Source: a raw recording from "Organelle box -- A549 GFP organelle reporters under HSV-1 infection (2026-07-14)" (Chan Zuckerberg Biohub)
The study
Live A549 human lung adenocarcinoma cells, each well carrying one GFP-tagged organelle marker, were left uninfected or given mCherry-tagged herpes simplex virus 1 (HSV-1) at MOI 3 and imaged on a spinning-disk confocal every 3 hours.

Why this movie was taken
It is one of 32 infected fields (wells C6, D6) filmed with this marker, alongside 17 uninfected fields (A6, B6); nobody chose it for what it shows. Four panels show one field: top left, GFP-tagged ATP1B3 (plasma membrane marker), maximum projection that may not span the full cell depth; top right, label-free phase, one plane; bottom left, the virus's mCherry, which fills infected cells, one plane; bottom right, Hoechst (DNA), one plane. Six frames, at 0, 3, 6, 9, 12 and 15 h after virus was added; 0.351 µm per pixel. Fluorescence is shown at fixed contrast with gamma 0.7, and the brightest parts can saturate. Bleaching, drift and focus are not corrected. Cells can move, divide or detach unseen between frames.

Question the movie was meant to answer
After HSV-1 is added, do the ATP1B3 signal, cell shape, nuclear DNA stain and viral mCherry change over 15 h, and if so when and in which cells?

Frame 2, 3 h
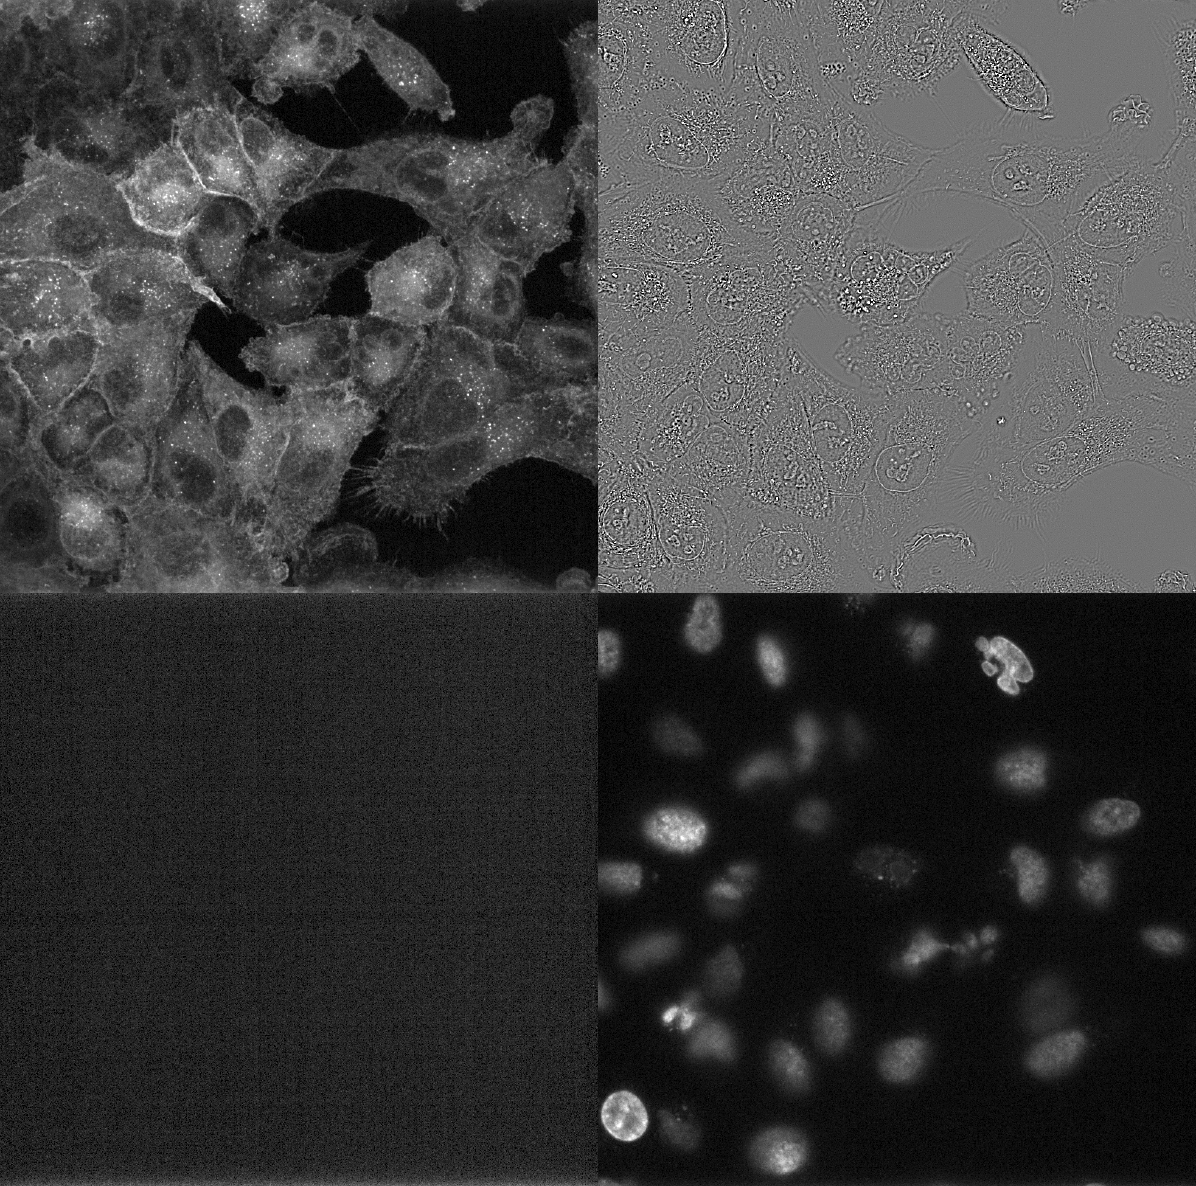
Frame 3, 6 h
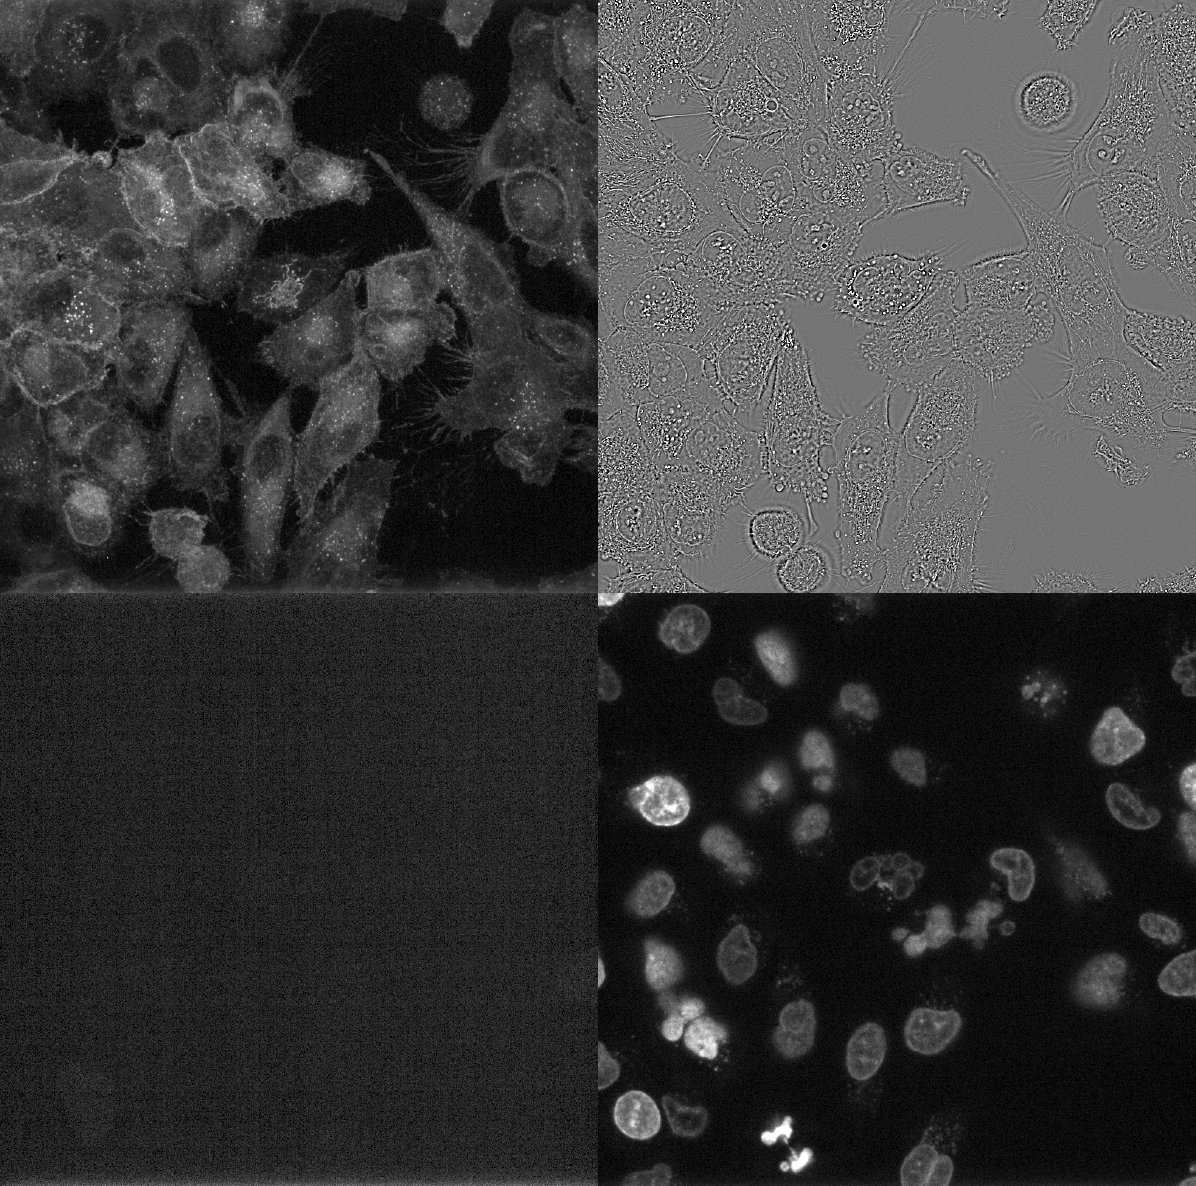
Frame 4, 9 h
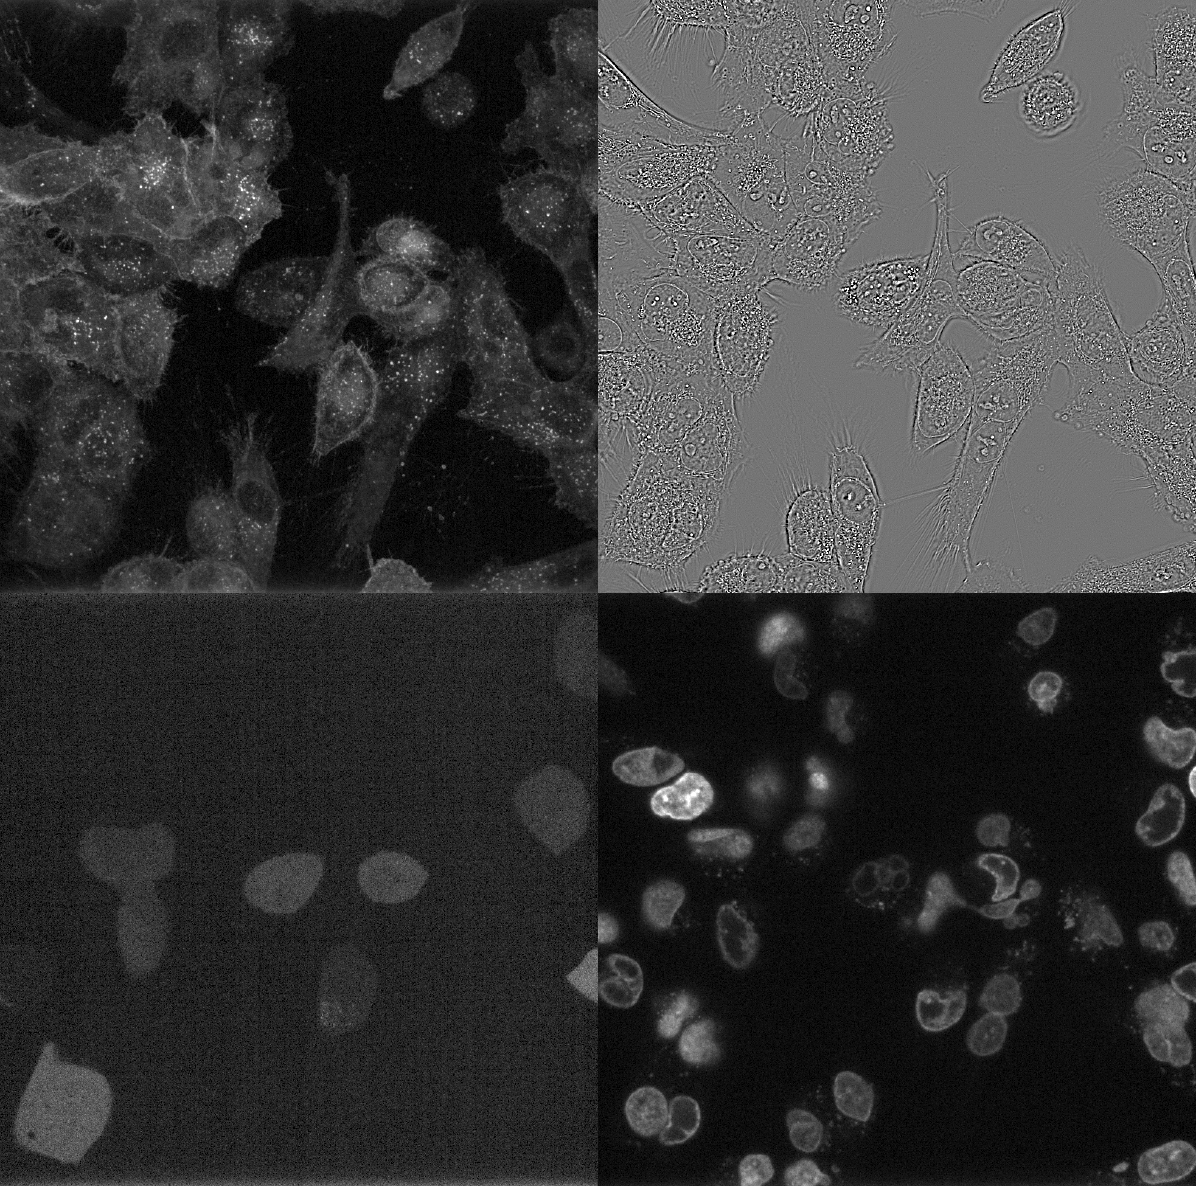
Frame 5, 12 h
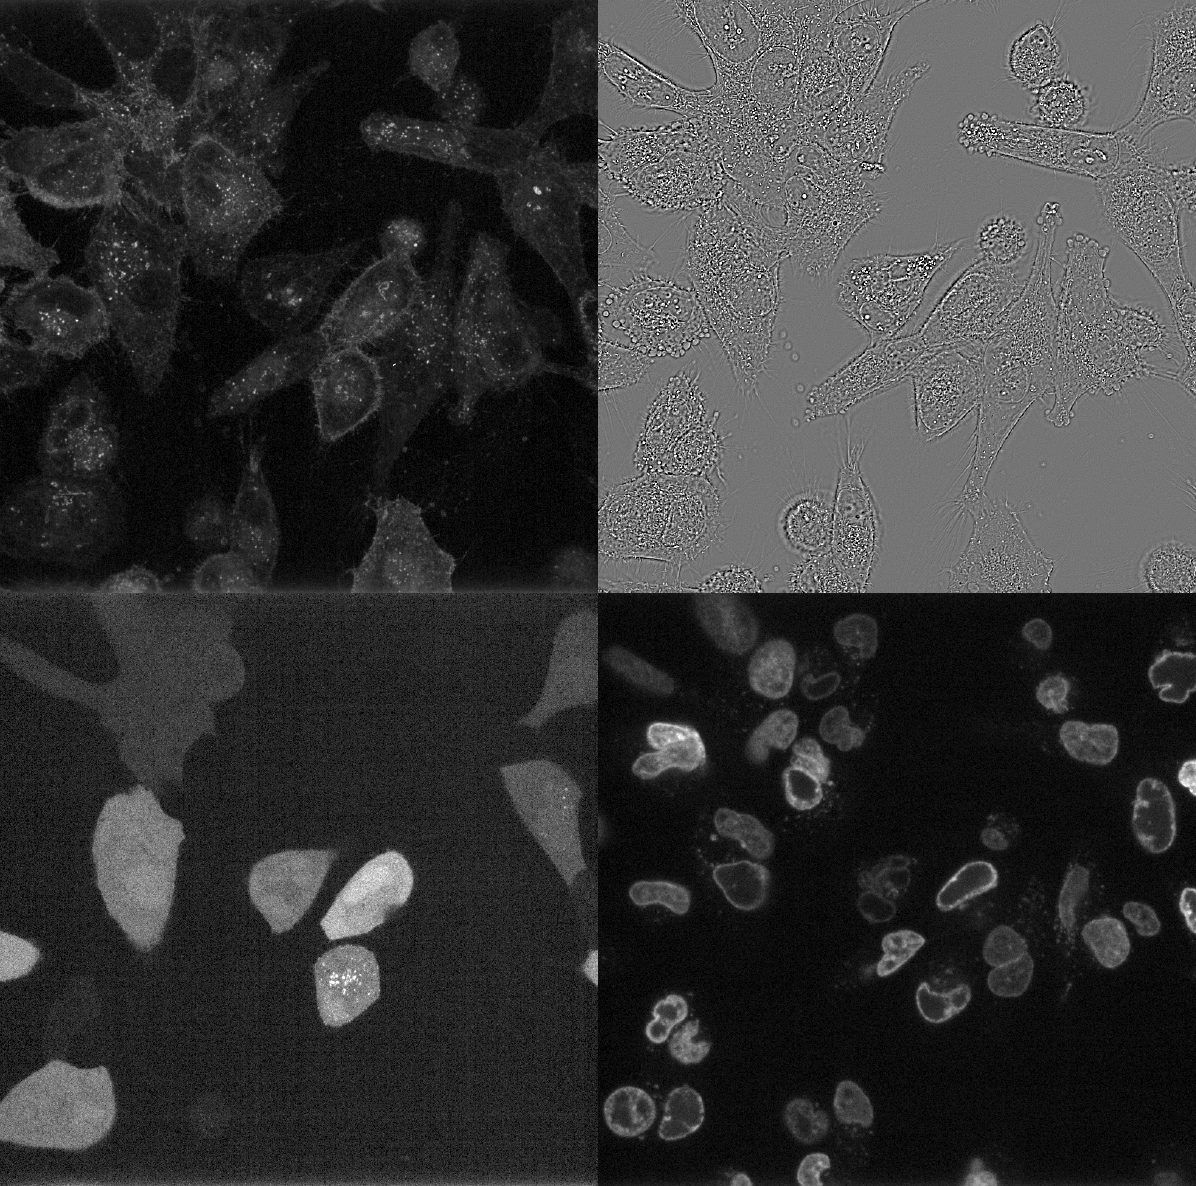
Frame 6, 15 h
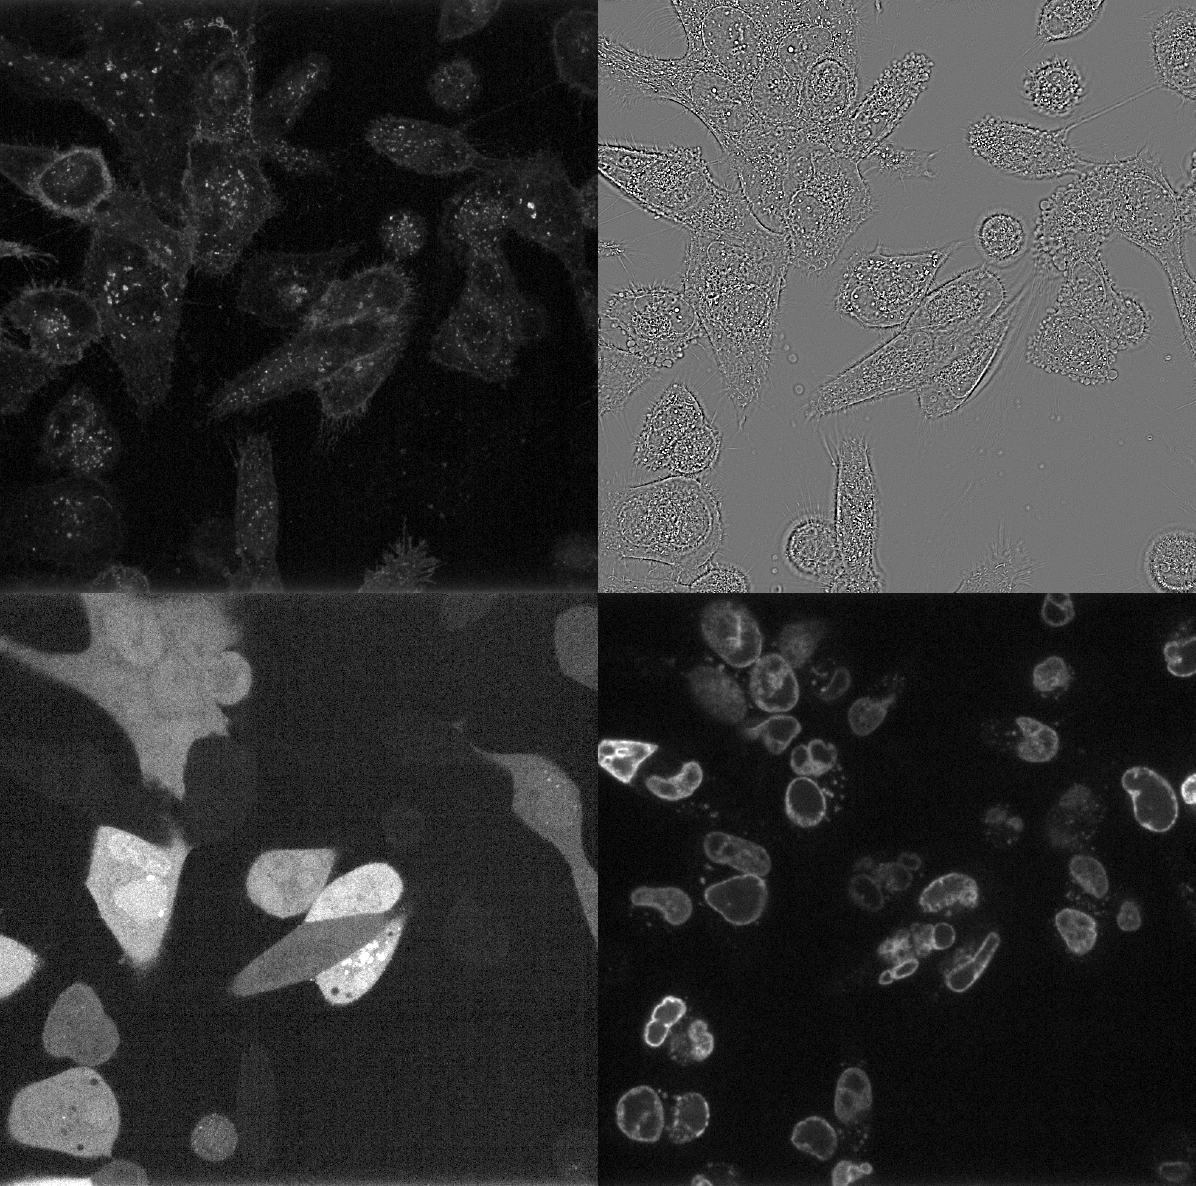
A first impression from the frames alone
A cluster goes from dark to near-uniform mCherry across several nuclei, as a syncytium would. Seen: the cluster is dark at 9 h, evenly weak at 12 h and brighter but still near-uniform at 15 h. Several nuclei lie inside it, and ATP1B3 marks its outer border but little inside. Central neighbours in contact keep sharp mCherry differences, so contact alone does not equalise the signal. Known: HSV-1 glycoproteins can drive cell fusion, and syncytial strains exist. Inference: fusion occurred within this cluster and spread one cell's reporter through it. The general ATP1B3 loss weakens the evidence from missing inner borders, and synchronous infection or overlap could also give even mCherry.

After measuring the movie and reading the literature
Herpes-infected lung cells probably merge into one
In one of four infected movies, a patch of lung cells with four to six nuclei lit up evenly with the herpes virus's red reporter while touching neighbours stayed dark or became much brighter, probably because several cells had fused, although fusion itself was not tested.

Fusion was not tested directly: no bleaching, membrane dye, z-stack or fusion block is available, and uninfected wells lack the reporter. What follows rests on one cluster in one of four infected movies.

Herpes simplex virus can make infected cells fuse, but this is reported to be rare in HSV-1 infections. The first reader suspected it in the upper-left cluster. The even red signal is real. At 9 h nuclei there read 2-8 units. At 12 h three central nuclei read 85, 81 and 85, and one in a long arm 68. At 15 h five nuclei read 296-353; a sixth, in a rounded lobe of uncertain identity, reads 332. Signal changes sharply only at the outer edge, to almost nothing on one side and to a two- to fourfold brighter cell on another.

Among other connected groups of positive nuclei in the four infected movies, none was as even: 0 of 130 four-nucleus sets at 12 h, and 0 of 149 four-nucleus and 0 of 190 five-nucleus sets at 15 h. The sets overlap and the cluster was chosen after being seen. With three nuclei, 3 of 72 other sets match it, so the case depends on the larger group.

Fusion is the best explanation, at about 75%. At 9 h the left spindle cell and the upper cell were separated by a strip that looks like empty substrate, yet they share a similar red level at 12 h. In C6_5 a touching, infected group keeps membrane borders and red steps.

Several measurements weaken it. Inner ATP1B3 lines cannot be scored, and a streak and a ring persist inside. Cytoplasm patches vary 13-18%. The C6_5 cells partly converge without losing borders. The split between matching and differing neighbour pairs is weaker at 15 h. None of three other infected movies repeats it.

That one cell's reporter spread to others is not shown: no bright donor is visible at 9 h. The number of fused cells is unknown, because nuclei cannot be followed across three hours and the upper cell may already have had two.

Projection cannot explain the even red signal, which is a single plane; drift and edge glow were checked. The GFP is a projection and may hide borders.

The record does not report this and has no paper. HSV-1 syncytia are well known; the nearest paper opened shows strain-dependent syncytia in fixed Vero cells. This is a new example of a known event. Its use is a caution that some nuclei in this dataset may not be independent cells.

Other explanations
- Synchronous infection of separate touching cells: ~0.1. For: MOI 3; partial convergence in C6_5. Against: 0 of 130 / 149 / 190 connected sets as even.
- Pre-existing multinucleate cell(s), or a link outside the frame: ~0.1. For: the upper cell at 9 h may be binucleate; uninfected baseline unmeasured; cluster cut by the frame edge. Against: in-frame gap between two members at 9 h. It may explain part of the nuclear count.
- Overlapping cells: ~0.03. The mCherry is one confocal plane, not a projection, and overlaps elsewhere in the field show steps. The right lobe at 15 h may be a separate overlying cell; leaving it out does not change the result.
- Display or processing artefact: ~0.02. GFP is a maximum projection and could blur or hide borders, which is one reason ATP1B3 is not used. The mCherry is a single plane, unaveraged; size reduction and gamma cannot create equal levels bounded by sharp steps. Drift and edge glow were measured. Only six frames at 3 h mean the joining itself falls between frames.

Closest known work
Nearest: PMC10675736 (opened). Same: HSV-1 syncytia; of two isolates one fuses strongly, the other shows only a small portion of membrane fusion. A549 is listed among its cell lines. Differs: syncytia assayed in fixed Vero cells, MOI 0.01, 24 h, ZO-1 stain. Left as new: only the setting, one live A549 cluster at MOI 3 with an even reporter rise between 9 and 15 h.
Others:
- PMC5962101 (passages read): says fusion rarely occurs in HSV-1 infections, and that gene variants or salubrinal cause it; Vero, HaCaT and other cells, not this time course.
- PMC12499918 (opened): gK, gB and gD mutants make syncytia, EGFP imaging, nuclei counted, fusion on entry at high MOI for gK mutants; Vero, known mutants.
- PMC5142513 (passages read): HSV-encoded eGFP passes between mesothelioma cells over ~10-12 h through nanotubes, not fusion.
- PMC13556964 (review, passages read): syncytium-forming HSV-1; no such data.

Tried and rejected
- Loss of inner ATP1B3 borders: line scans are dominated by puncta and do not separate inner from outer borders. Rejected as evidence.
- A three-nucleus version of the evenness test: 3 of 72 other sets match, so it does not discriminate.
- Random-draw P values: replaced as main evidence by connected sets.
- Top-edge 'positive' nuclei at 9 h (49 and 18 units): largely edge glow.
- Possible second fusion in the field: two cells with an ATP1B3 line between them at 9 h read 49-75 across it and form one territory with two segmented nuclei at 316-347 by 12 h. Levels already differ by up to ~1.5-fold; suggestive only.
- C6_5 central group as a repeat: keeps borders and steps, so it is a counter-example.
- Inward movement of the arm nucleus by 15 h: identity not tracked, not used.
- First drift script failed; redone in a check.

